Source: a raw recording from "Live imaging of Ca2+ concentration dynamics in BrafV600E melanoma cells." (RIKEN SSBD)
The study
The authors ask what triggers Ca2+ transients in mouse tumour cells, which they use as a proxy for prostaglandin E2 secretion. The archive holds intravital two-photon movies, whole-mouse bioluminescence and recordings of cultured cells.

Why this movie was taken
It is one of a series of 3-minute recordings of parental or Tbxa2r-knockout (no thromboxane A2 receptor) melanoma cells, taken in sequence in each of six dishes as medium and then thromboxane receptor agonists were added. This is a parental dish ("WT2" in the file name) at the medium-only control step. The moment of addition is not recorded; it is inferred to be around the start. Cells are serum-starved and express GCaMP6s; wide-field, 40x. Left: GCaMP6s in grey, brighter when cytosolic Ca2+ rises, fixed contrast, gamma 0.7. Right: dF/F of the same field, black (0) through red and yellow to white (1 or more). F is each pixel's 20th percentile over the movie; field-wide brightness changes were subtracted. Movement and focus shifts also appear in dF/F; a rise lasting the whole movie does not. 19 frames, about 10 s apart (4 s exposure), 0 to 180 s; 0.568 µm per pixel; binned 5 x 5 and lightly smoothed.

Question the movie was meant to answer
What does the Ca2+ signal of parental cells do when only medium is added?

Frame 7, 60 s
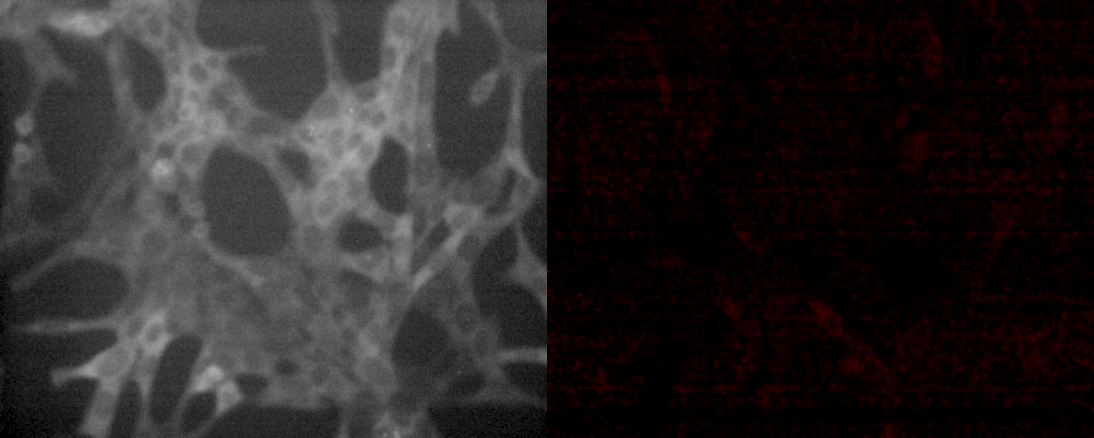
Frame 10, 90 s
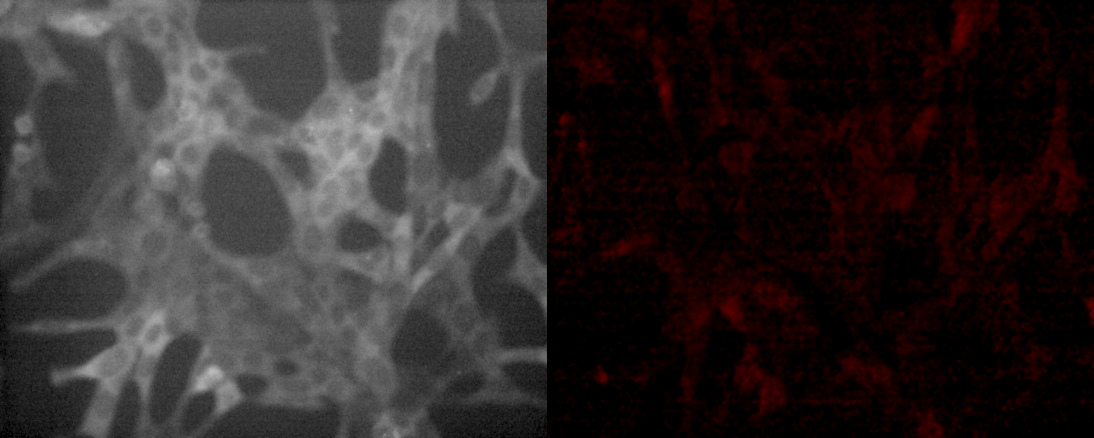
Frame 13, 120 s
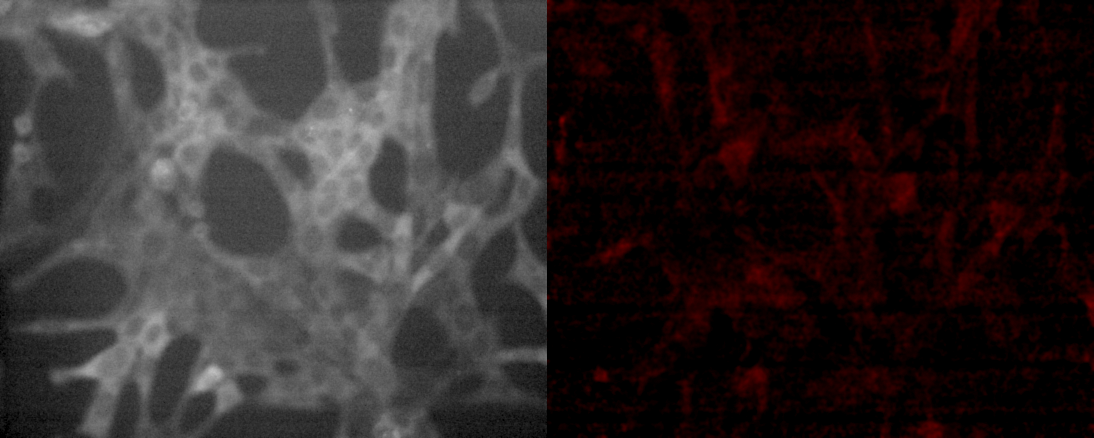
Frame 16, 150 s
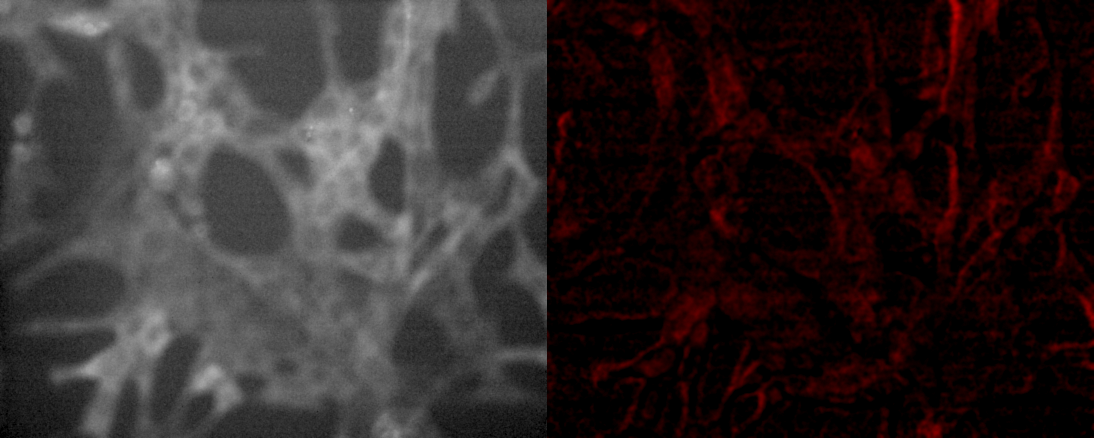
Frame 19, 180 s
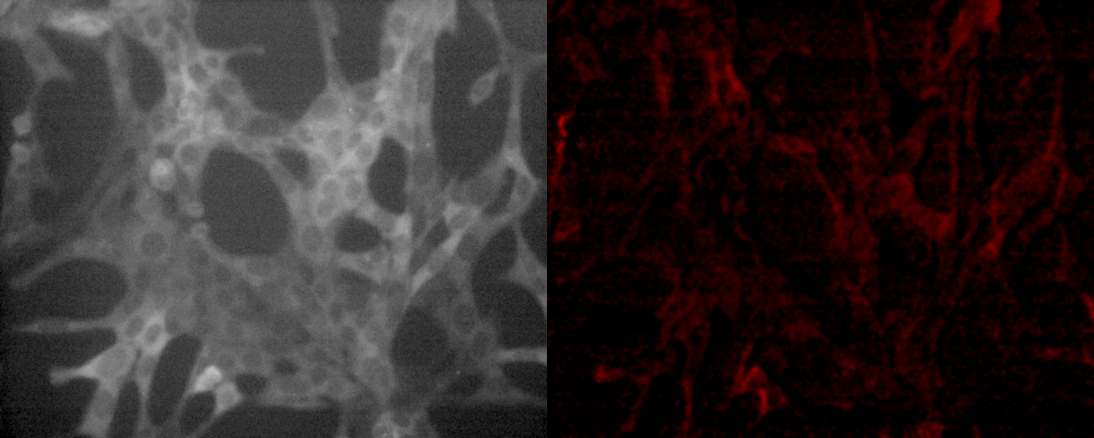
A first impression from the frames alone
A thin process of about 130 µm carries the strongest Ca2+ transient, and its middle lights last. Seen: the upper end brightens at 130-140 s and is bright at 150 s, when the lower stretch beside the gap is also raised while the middle is dimmer. At 160 s the whole length is one narrow bright line, and most of it is gone by 170 s. It is also visible in the grey image. Inference: one wave from the top does not simply explain a lit lower part before the middle. Two initiation sites converging on the middle, or two aligned processes firing in turn, fit better. Known from other work: in glioma, long tumour microtubes carry Ca2+ signals between cells. The notes give a one-way speed, but the order of activation may rule out a single direction. The 150 s frame is defocused, which weakens the middle-last reading.

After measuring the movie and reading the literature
Thin melanoma strand lights from ends, middle last
In one dish of mouse melanoma cells given only medium, one hair-thin strand at least 0.13 mm long brightened in its upper and lower parts before its middle, but the upper part seems to split into two paths, so it may be two neighbouring cells or one forked cell rather than one long signalling process.

What cannot be tested comes first: nothing here shows how many cells make up this line. There is no membrane or nuclear marker, frames are 10 s apart, and there is one event.

The observation itself holds. In a parental melanoma dish given only medium, a ridge 2-5 µm wide and about 130 µm long, cut off by the top of the field, flares along the right edge of a gap at 160 s, in grey as well as in dF/F. It is the brightest event of this movie but not of the dataset. Drift is under a pixel.

The weak point was the defocused 150 s frame. With the baseline blurred to match, the lower stretch is raised by 6.8-9.2 counts and the middle by -6.3 to 0.3, under four baselines and three blur widths; the control 99th percentile is 3.5-5.7. An equally blurred 160 s frame still shows its middle. Along the line, the fraction of the 160 s signal present at 150 s is about 0.9 at y60, zero at y120-132, and about 0.6 in the lower stretch. One wave from top to bottom is very unlikely. Binning and smoothing would not leave a dark middle between lit ends.

The first reader treated it as one process, with two aligned processes as an alternative. The geometry leans to the alternative, weakly. At y92-108 the 150 s ridge lies at x 395-397 and the 160 s ridge at x 403, 3.5-4.5 µm apart, and at 160 s both peaks are resolved. Wide-field projection can superimpose two slender cells in this way. Three measurements go against it: the left limb is faint at 150 s (6.7 counts against a control maximum of 7.3), it remains raised at 160 s instead of fading with the upper line, and the paths coincide above y about 70. A similar left path at 140 s turned out to be slow background present since 120-130 s. So two aligned cells (about 0.45) and one forked or bipolar cell (about 0.37) are close, and the second includes the more novel reading of Ca2+ starting at both ends. The cause of either is untested, and so is a tumour microtube relay.

No such line appeared in 0 of 5 other movies by the filter that finds this one, so nothing ties it to medium. The record has no text or figures, and the source paper could not be found. The nearest paper opened reports Ca2+ moving through glioblastoma microtubes; what is left as possibly new is the ends-first order in one melanoma line. The literature search was cut short.

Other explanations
1. One forked or bipolar cell whose upper and lower processes light before the thicker middle, either from two initiation sites or because thin processes rise faster than a body. For: ratio minimum at y120-132, in the thickest, brightest stretch; joined paths above y 70; left limb and straight line both lit at 160 s. Against: the upper ridge at 150 s leaves the straight path. About 0.37.
2. One top-to-bottom wave on one process. Against: lower stretch lit at 150 s with the middle at baseline under all 12 baseline and blur choices. About 0.05.
3. Tumour microtube or nanotube relay between cells. For: thin and long. Not testable: no marker, no ordered firing of identified end cells. About 0.08.
4. Focus, movement or processing. Line: bright in sharp frame 17, present at the top in sharp frame 15, mostly gone in sharp frame 18; about 0.02. Lower segment at 150 s produced by defocus: about 0.05. Binning and smoothing can widen a line, and the 4 s exposure can grade a front, but neither would put a dark middle between two lit ends. Projection in z (wide-field) can superimpose two cells into one line, and this is what the best explanation proposes.

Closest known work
Nearest opened: PMC11457690 (by keyword), cultured glioblastoma: Ca2+ transients move between tumour cells through tumour microtubes. Same: Ca2+ in thin tumour-cell processes. Differs: glioma; the passages read use cell traces and give no ends-before-middle order.
PMC10945702 (opened by keyword): Ca2+ transients in single MDCK cells trigger PGE2 discharge; notes frequent transients in melanoma tissue. Differs: no order of activation along a process in the passages read.
PMC7226329 (opened by keyword): review; intercellular calcium waves in astrocytoma. Differs: glioma, no subcellular order in the passages read.
PMC4424843 (not opened): microglial intracellular Ca2+ after injury.
Left as possibly new: the ends-before-middle order in one melanoma line, n = 1. Three targeted queries (converging waves, process-to-soma waves, nanotube propagation) were refused, so absence in print is not established.

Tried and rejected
Defocus as cause of the lit lower segment or as a mask of the middle: rejected. Drift as cause of the path divergence: rejected. My own earlier reading that the divergent left path is already active at 140 s and fades at 160 s: withdrawn; at 140 s it is slow background, and at 160 s it is still raised. Precise wave speed: abandoned.

